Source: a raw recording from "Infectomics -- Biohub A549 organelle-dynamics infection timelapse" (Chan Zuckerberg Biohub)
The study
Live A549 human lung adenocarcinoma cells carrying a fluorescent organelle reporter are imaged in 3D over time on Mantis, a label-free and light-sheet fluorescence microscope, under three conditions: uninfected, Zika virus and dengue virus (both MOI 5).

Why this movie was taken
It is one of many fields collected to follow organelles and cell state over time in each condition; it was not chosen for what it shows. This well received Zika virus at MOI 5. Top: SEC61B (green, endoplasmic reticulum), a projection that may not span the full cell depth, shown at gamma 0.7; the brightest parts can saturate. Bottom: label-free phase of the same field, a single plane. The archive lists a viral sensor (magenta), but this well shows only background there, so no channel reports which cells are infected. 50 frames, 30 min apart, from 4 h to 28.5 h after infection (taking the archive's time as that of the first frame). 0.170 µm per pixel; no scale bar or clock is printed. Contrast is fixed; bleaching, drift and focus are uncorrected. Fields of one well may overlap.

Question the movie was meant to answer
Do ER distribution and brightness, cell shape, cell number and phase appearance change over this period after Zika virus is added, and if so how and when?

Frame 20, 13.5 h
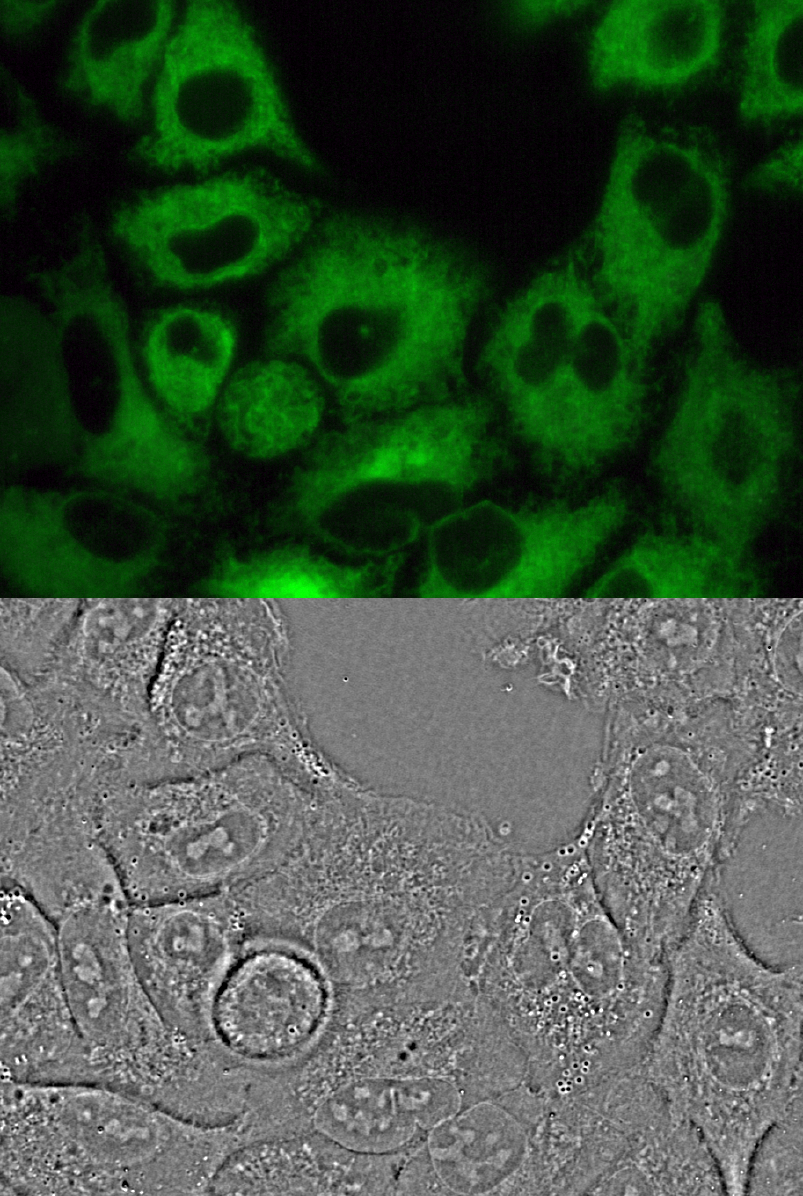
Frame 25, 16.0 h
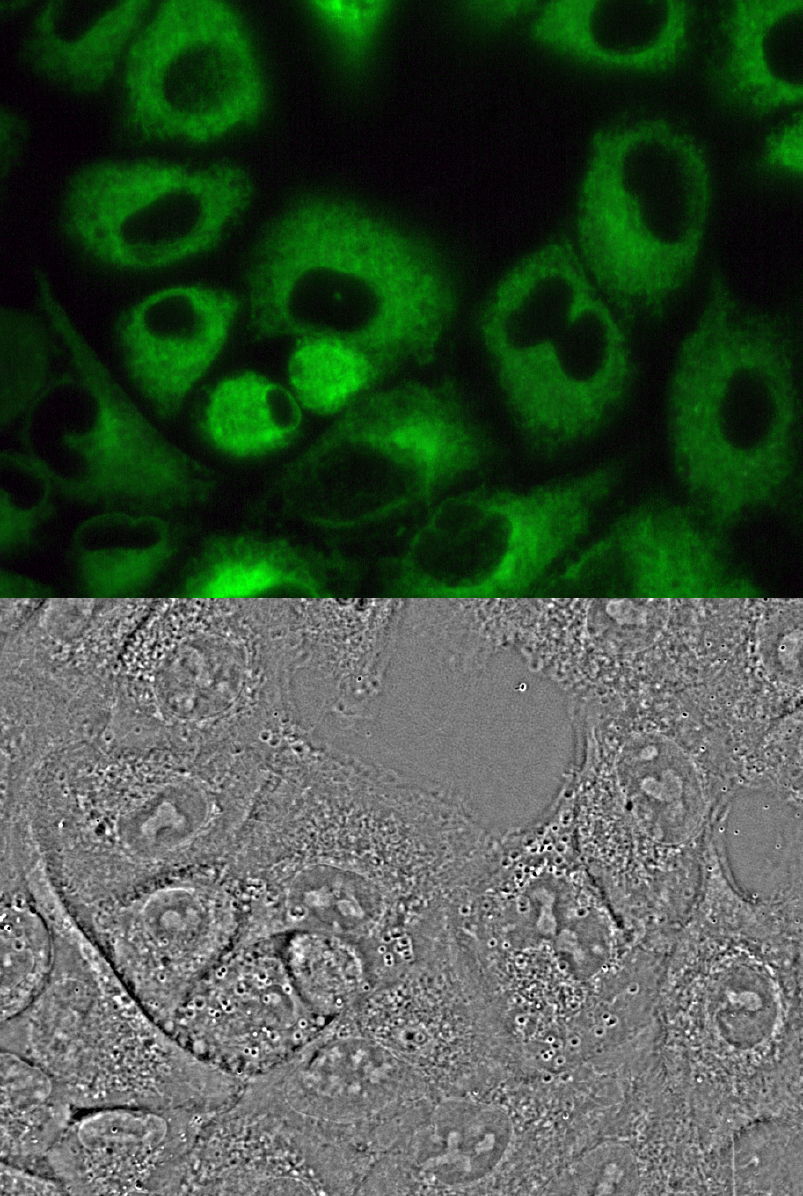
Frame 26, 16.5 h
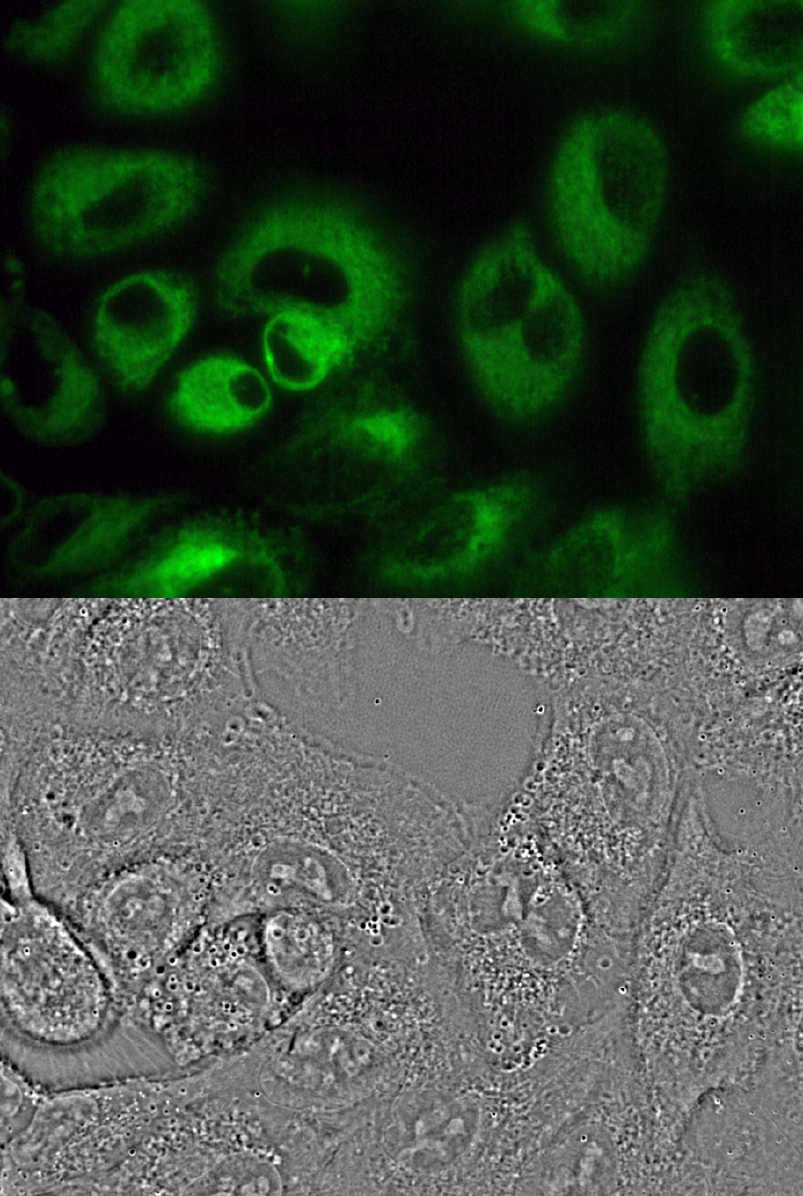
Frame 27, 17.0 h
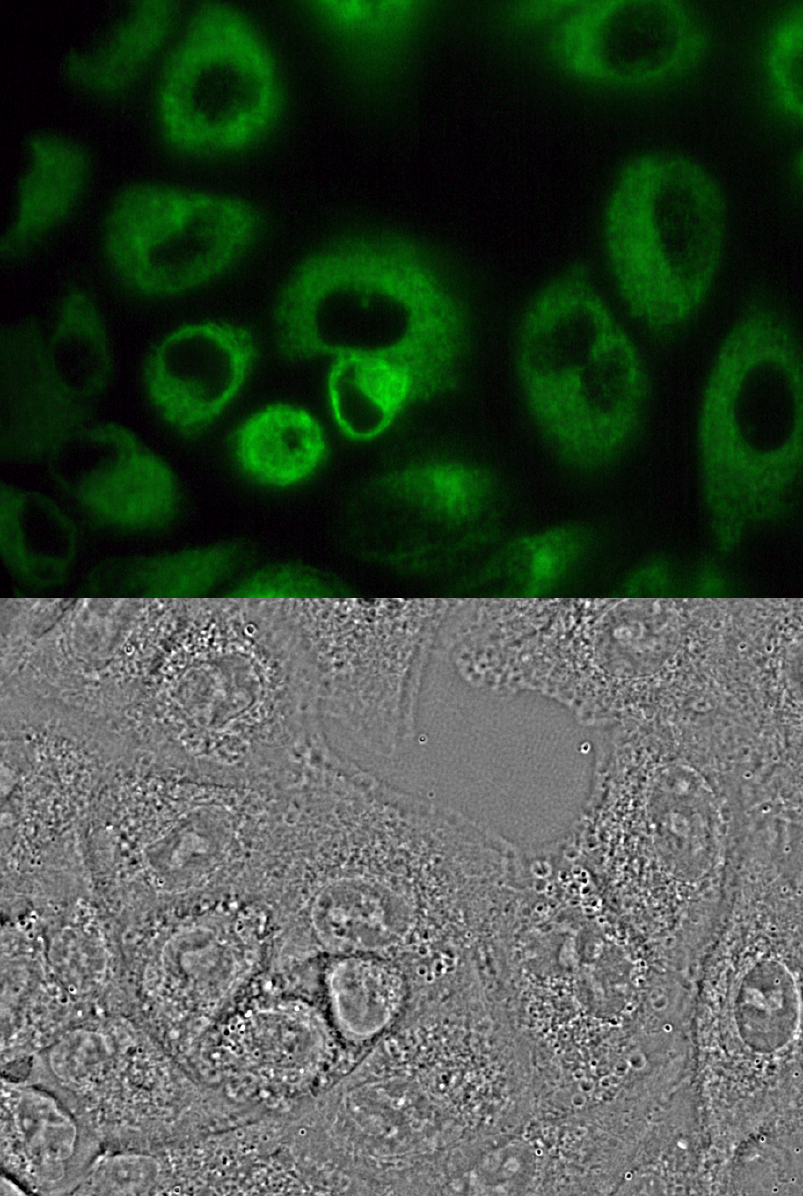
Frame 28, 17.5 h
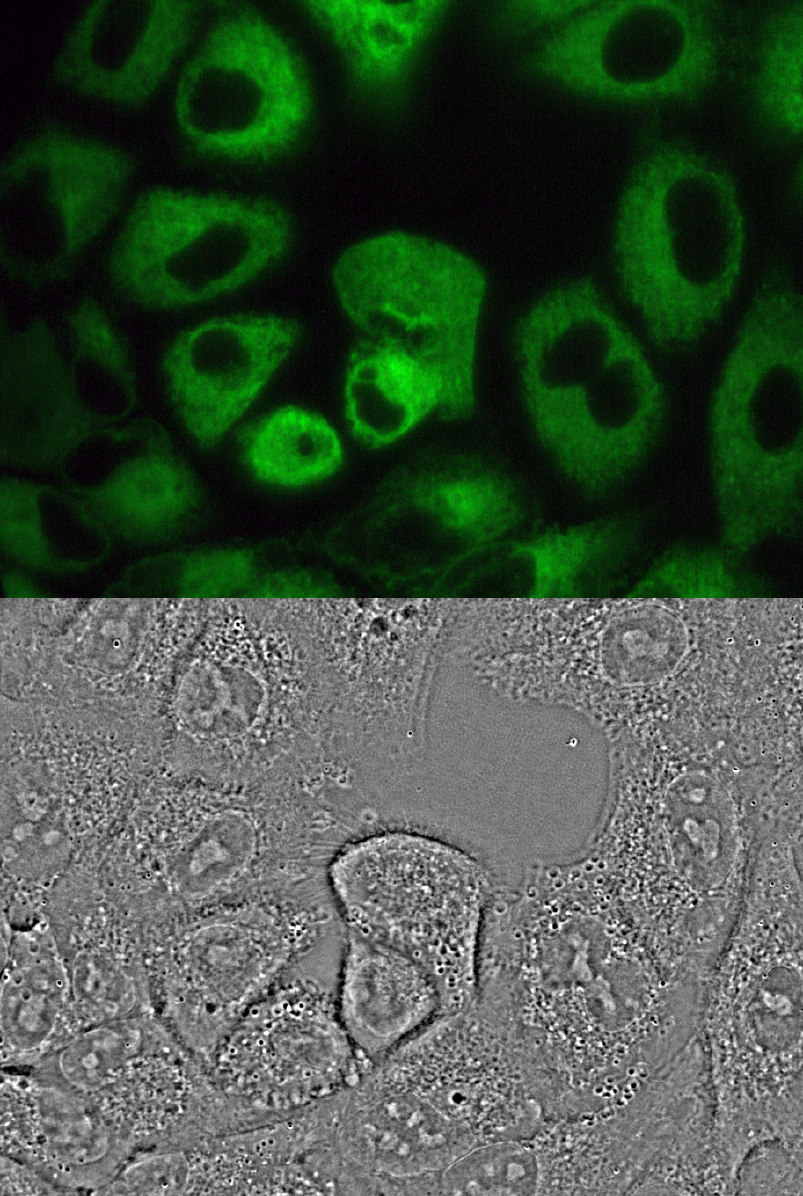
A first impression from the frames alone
Two adjacent cells each gather a compact juxtanuclear ER mass hours before each collapses. Seen: the flat, dim cell gathers bright SEC61B-marked ER on one side of its nucleus from about 13 h, tightening around a dark granule by 17.5-21.5 h, and collapses at 25 h. Its right-hand neighbour carries a similar dense patch beside a large nucleus from about 16.5 h to 27 h, and that position holds blebs and dim, broken ER at 27.5-28.5 h. If the tracking is right, two of the three likely deaths followed long-lived ER masses, which the notes link only for the first cell. Known from other work: Zika concentrates ER into perinuclear replication sites. Inference: the mass may mark infected cells, with death following roughly 10-12 h later. Other cells with ER masses survive to the end, so a mass is not sufficient.

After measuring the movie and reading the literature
Condensed ER beside nucleus in Zika-exposed cells
In lung cells given Zika virus, two neighbouring cells kept a dense clump of endoplasmic reticulum beside the nucleus for many hours and then died, but at least four similar cells with clumps lived to the end and two cells without one died, so the clump looks like a known virus-linked structure and not like a sign of coming death.

No marker shows which cells are infected, and the movies hold too few deaths for a survival test; both limits apply to everything below.

The two cells named by the first reader do carry dense endoplasmic reticulum beside the nucleus, and both die (2 of 2). Tracking settles the reader's doubt: the right-hand cell is the one that blebs at 27.5 h. In the left cell, ER gathers by 12-13 h, shrinks unevenly from about 62 to 25 µm2, is a ring around a phase-dark granule at about 18.5-19 h, and the cell collapses by 25 h. A bright ball remains in the corpse. The right cell is weaker evidence: its patch is broad, does not tighten, and is already visible at 8-11 h. The signal is unsaturated. Projection can pile up thick perinuclear ER, and focus shifts alter contrast, so area trends are approximate.

Compact masses were scored in 9 of 30 Zika crops, 4 of 10 dengue crops and 0 of 20 uninfected crops, about 10 cells in all. This scoring was only partly blind, used two time points, and missed the right cell and one other mass in the main movie. Two automatic detectors found similar numbers of dense spots in infected and uninfected fields. The condition difference is therefore suggestive.

The proposed link to death is not supported. Of at least six cells with masses that I followed, two died and at least four lived to the end: one at the bottom edge of this movie, which even rounded, blebbed and re-spread with its mass, one in each of two other Zika fields, and one dengue cell. Of four deaths with a readable history, two had no mass: this movie's right-edge cell, which had scattered puncta, and a spindle-shaped dengue cell. A mass was neither necessary nor sufficient; a modest association cannot be excluded.

The best explanation, inferred, is the known flavivirus replication compartment. A compact toroidal viroplasm beside the nucleus is published for Zika, and for dengue later than seen here (PMC8699624). Live convergence of ER into perinuclear compartments is published in HeLa cells (PMC10754076). In A549 cells the one-sided cluster is reported as aggresome-like and delaying death (PMC13288479), which runs against the reader's suggestion.

The dataset record reports no result. This is a real example of a known structure. What is left as new is one cell's tightening mass, and the second cell died without tightening. Staining for viral RNA and NS3, with tracking across all fields, would decide.

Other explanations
1. Ordinary juxtanuclear ER density of A549 cells: about 15% for cell 1, 40% for cell 2. For: detectors find dense perinuclear ER everywhere, uninfected fields included; cell 2's patch is broad and early. Against: no compact mass scored in 20 uninfected crops.
2. Aggresome-like ER body at the centrosome: not exclusive with the viral reading; PMC13288479 reports that Zika clusters in A549 are aggresome-like. This movie cannot separate them.
3. ER wrapping a large granule or lysosome: about 10% for cell 1 (the granule sits in the hole at frames 30-31); not supported for cell 2.
4. Focus, projection, gamma or saturation artefact: about 5% for existence. A projection can pile thick perinuclear ER into a bright patch and focus shifts (frames 26-27, 36-38) change its contrast and size, but the mass persists in sharp frames, is unsaturated and I linearised the gamma. The area trend could still be partly bleaching or focus.
5. Deaths as a general late effect in infected wells, independent of masses: favoured for the death link, but untested; death rate in the uninfected fields was not counted.

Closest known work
Nearest: PMC8699624 (opened). Zika condenses ER into a compact toroidal viroplasm beside a concave nucleus in SNB19 cells, mature in 23% of infected cells at 12 h and 79% at 24 h; DENV2 forms similar ones, mature at 48 h, later than the dengue masses here, which is a mismatch. Same: shape, place, Zika timing. Differs: cell type; passages read do not link it to death.
PMC10754076 (opened): live ER reporter in Zika-infected HeLa; clusters converge into perinuclear compartments of 50-300 µm2, rising from 16 h. Same: live ER concentration. Differs: cell 1 is smaller (25-62 µm2) and starts by 12-13 h.
PMC13288479 (opened): Zika/West Nile clusters on one side of the nucleus in A549 are aggresome-like and delay death pathways. Same: cell line and one-sided cluster. Differs: fixed and population assays in passages read; points against the mass heralding death.
PMC9640912 (opened): live dengue reporter; perinuclear ER signal rises over 20 h. Differs: intensity, not masses or deaths.
PMC7708840 (abstract only): Zika-induced dense tubular matrices in central ER.
Left as new: only single-cell detail in one cell (tightening and persistence in the corpse).

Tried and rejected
Whole-field compactness detector: total peaks overlap between conditions (Zika 1396, 1381, 1496; uninfected 1153, 1676; dengue 1573). Ring-percentile detector with linking: tracks spanning at least 9 frames 44, 61, 48 (Zika), 26, 41 (uninfected), 80 (dengue), not specific. Both rejected. Gallery scoring replaced them; only one of 10 main-movie crops scored positive, and it was cell 1. Deaths not counted because the cells were dim or partly out of frame: other Zika fields, where no mass was visible beforehand. Also not counted: a dengue cell dying at frame 45 that had dense ER beside its nucleus earlier but little by frames 41-44, ambiguous either way. Rounded cells late in uninfected field 001000 were not classified as division or death.

